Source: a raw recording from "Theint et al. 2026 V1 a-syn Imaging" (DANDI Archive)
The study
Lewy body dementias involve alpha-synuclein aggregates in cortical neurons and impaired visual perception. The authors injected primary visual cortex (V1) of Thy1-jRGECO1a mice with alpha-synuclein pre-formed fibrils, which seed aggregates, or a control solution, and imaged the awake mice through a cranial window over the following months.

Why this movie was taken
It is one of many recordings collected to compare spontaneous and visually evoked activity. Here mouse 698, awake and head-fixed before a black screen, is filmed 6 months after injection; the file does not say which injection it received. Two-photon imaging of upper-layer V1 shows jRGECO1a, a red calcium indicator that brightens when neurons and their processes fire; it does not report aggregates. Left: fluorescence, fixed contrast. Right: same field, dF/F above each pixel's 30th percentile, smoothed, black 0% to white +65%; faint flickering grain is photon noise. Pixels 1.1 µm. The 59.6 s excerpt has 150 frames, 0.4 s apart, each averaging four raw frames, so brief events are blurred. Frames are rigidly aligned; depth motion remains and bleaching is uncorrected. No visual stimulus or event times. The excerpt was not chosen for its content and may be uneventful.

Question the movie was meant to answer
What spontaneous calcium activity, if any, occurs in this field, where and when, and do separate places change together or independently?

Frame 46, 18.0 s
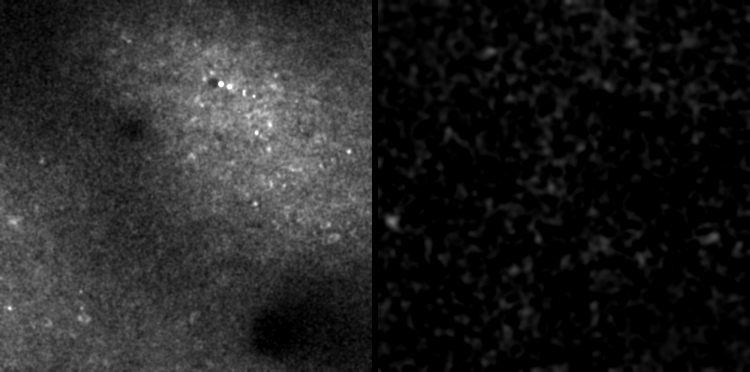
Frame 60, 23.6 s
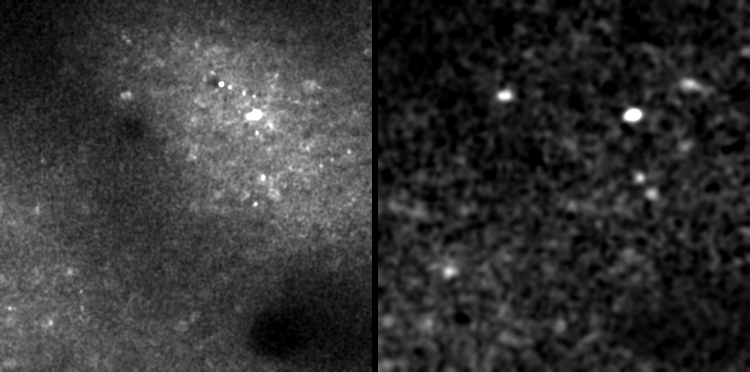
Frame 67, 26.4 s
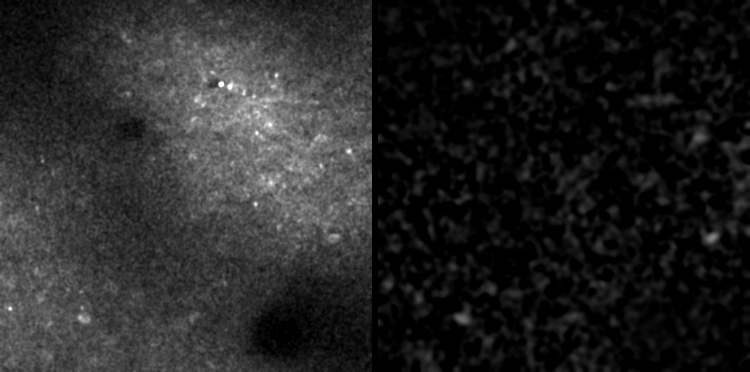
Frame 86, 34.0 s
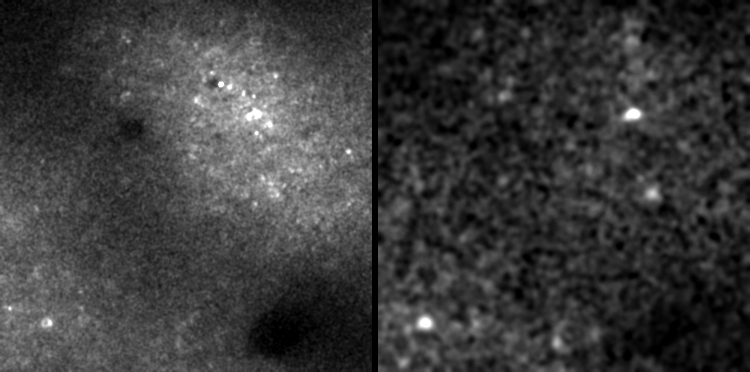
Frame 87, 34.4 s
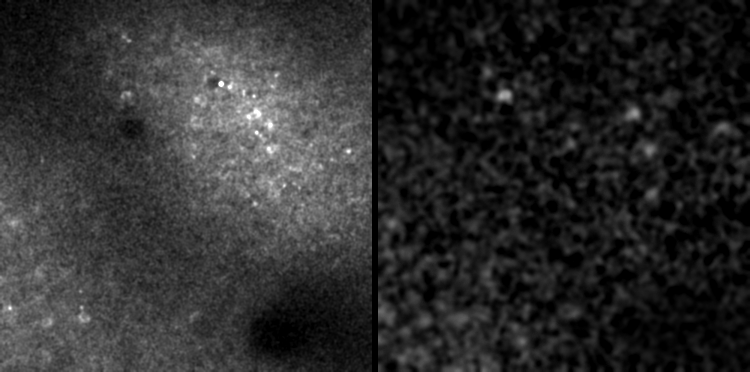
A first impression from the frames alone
A third recurring group: the pair at 50.8 s appears to be the pair from 13.6 s. Seen: the two sites that peak at 13.2-13.6 s lie at nearly the same places as the intense pair at 50.8-52.4 s, and the same deeper site is also lit at 13.6 and 50.8 s. The notes treated these as unrelated events. Inference: a small ensemble separate from the puncta-cluster core, reused about 37 s later. The lower member is slightly displaced between events, so a neighbouring cell or small movement is possible, and two main events are few.

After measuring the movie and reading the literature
Same two V1 spots light up together twice
Two cell-sized spots about 60 µm apart in one mouse's visual cortex brightened together at about 13 s and again at about 51 s, but each also brightened without a clear response in the other, and no larger group of sites was shown to recur with them.

Said first: the full-session test could not be run, because only this 59.6 s excerpt is available and no other movie shows the field. The test for a reused group came out against it.

What is seen is that the same two places light up twice. Two compact, soma-sized spots about 60 µm apart brighten by 43-50% at 12.8-14.0 s and by 57-92% at 50.0-52.0 s. Footprints match between events: 0.94 for the upper spot, 0.79 for the lower, 0.97 after a 3-pixel shift. The lower spot's displacement also occurs within single events, while surrounding puncta stay put.

Counted strictly, 2 of 3 upper and 2 of 4 lower episodes overlap (p=0.053); allowing 1.2 s, 3 of 3 and 3 of 4 (p=0.028). Continuous traces correlate at 0.67, above all shifts, and masks from the second event recover this earlier (r 0.64, p=0.009). Corrected for choosing among 3,509 pairs, p=0.037, and one other pair ranks higher. So correlation is likely, on few events.

Processing is an unlikely source. The correlation survives without ring subtraction (0.75) and with detrending (0.69), and empty pairs at the same spacing reach at most 0.23. Averaging four raw frames blurs order within 0.4 s; the excerpt limits the event count. The right-hand display was not used for these measurements.

The spots are not yoked. The lower fires at 38.0 s with the upper at baseline; the upper starts 0.8 s earlier at 50.0 s. This argues against two branches of one cell, which in awake V1 correlate at about 0.92, but does not exclude it.

"A small ensemble, reused" is not supported. Nine and sixteen of 85 sites are active in the two episodes and three are shared; chance gives 1.69 (p=0.22), and 15% of other windows share as many with the first event. The deeper site rises both times but weakly, is less tied to the lower spot (0.33), and all three coincide in one frame. A neighbouring ring-shaped cell joins only at 13 s. Lack of correlation with the puncta core is supported, though at 23.2 s the pair precedes a core event.

Cause is untested: shared input, connectivity and arousal all remain. Recurrent pairs exceed shifted data in 5 of 5 other movies, under a null that ignores moments when many cells are active. The nearest opened paper describes recurring spontaneous V1 ensembles in awake mice; only this pair is left as new. The source paper was unavailable and the injection is unstated, so nothing here bears on alpha-synuclein.

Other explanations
1. Chance overlap picked from many pairs. For: selection-corrected p only 0.037; strict episode test p=0.053; site-set overlap at chance. Against: held-out p=0.009, near-pair p=0.007, residual r=0.42 outside both episodes. About 14%.
2. Two processes of one neuron. Against: B at 38.0 s (z 7.2) with A at baseline; L5 tuft siblings correlate at about 0.92 with rare branch-specific events; spots look soma-sized. Not excluded: indicator and noise lower r. About 7%.
3. Arousal, movement or an unrecorded event driving many cells. For: recurrent pairs exceed shifts in all movies. Against a field-wide signal: correlation with the field mean 0.01 and 0.09. No behaviour record, so untested; it is one possible cause within the best explanation.
4. Depth or lateral motion. Against: local structure unchanged, no strip shift, 0 of 147 empty pairs at the same offset above r=0.23. About 3%.
5. A second overlapping cell at B. Against: the displacement occurs within events; overlapping cells in depth not excluded. About 6%.

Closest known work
Nearest: PMC8376248 (opened): spontaneous ensembles in L2/3 of awake mouse V1, defined by coactivity above circular-shift surrogates. Same: region, awake spontaneous state, recurring coactive cells, same kind of null. Differs: GCaMP6, no fibril injection, 5-min sessions over weeks, many cells. Left as new: only this particular pair in this mouse.
PMC8643497 (opened): S1 L2/3 after striatal alpha-synuclein fibrils; pairwise correlation unchanged when stationary, raised during whisking. Differs: region, group comparison; injection here unknown.
PMC6974354 (opened): awake V1 L5 tuft branches of one neuron, r about 0.92; used to test the one-cell rival.
PMC6181368 (not opened): Thy1-jRGECO1a lines.

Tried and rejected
CANNOT BE RUN: the whole session (only a 59.6 s excerpt supplied); another movie of this field (0 of 5 matched); behaviour or injection identity.
CAME OUT AGAINST: site-set recurrence (3 vs 1.69 expected, p=0.22); strict episode overlap (p=0.053); three-site ensemble (one frame, p=0.049).
REJECTED: neighbour or displacement at B; frame motion; whole-field drive and trend; core membership; ring subtraction or detrending creating the correlation.
OWN ERRORS: a 6 px mask and an automatic site at (257,160) missed C; a 4 px mask was used. Site detection varied between runs: maximum r for the field was 0.72 in a check, and the surrogate 95th percentile 0.61-0.65.

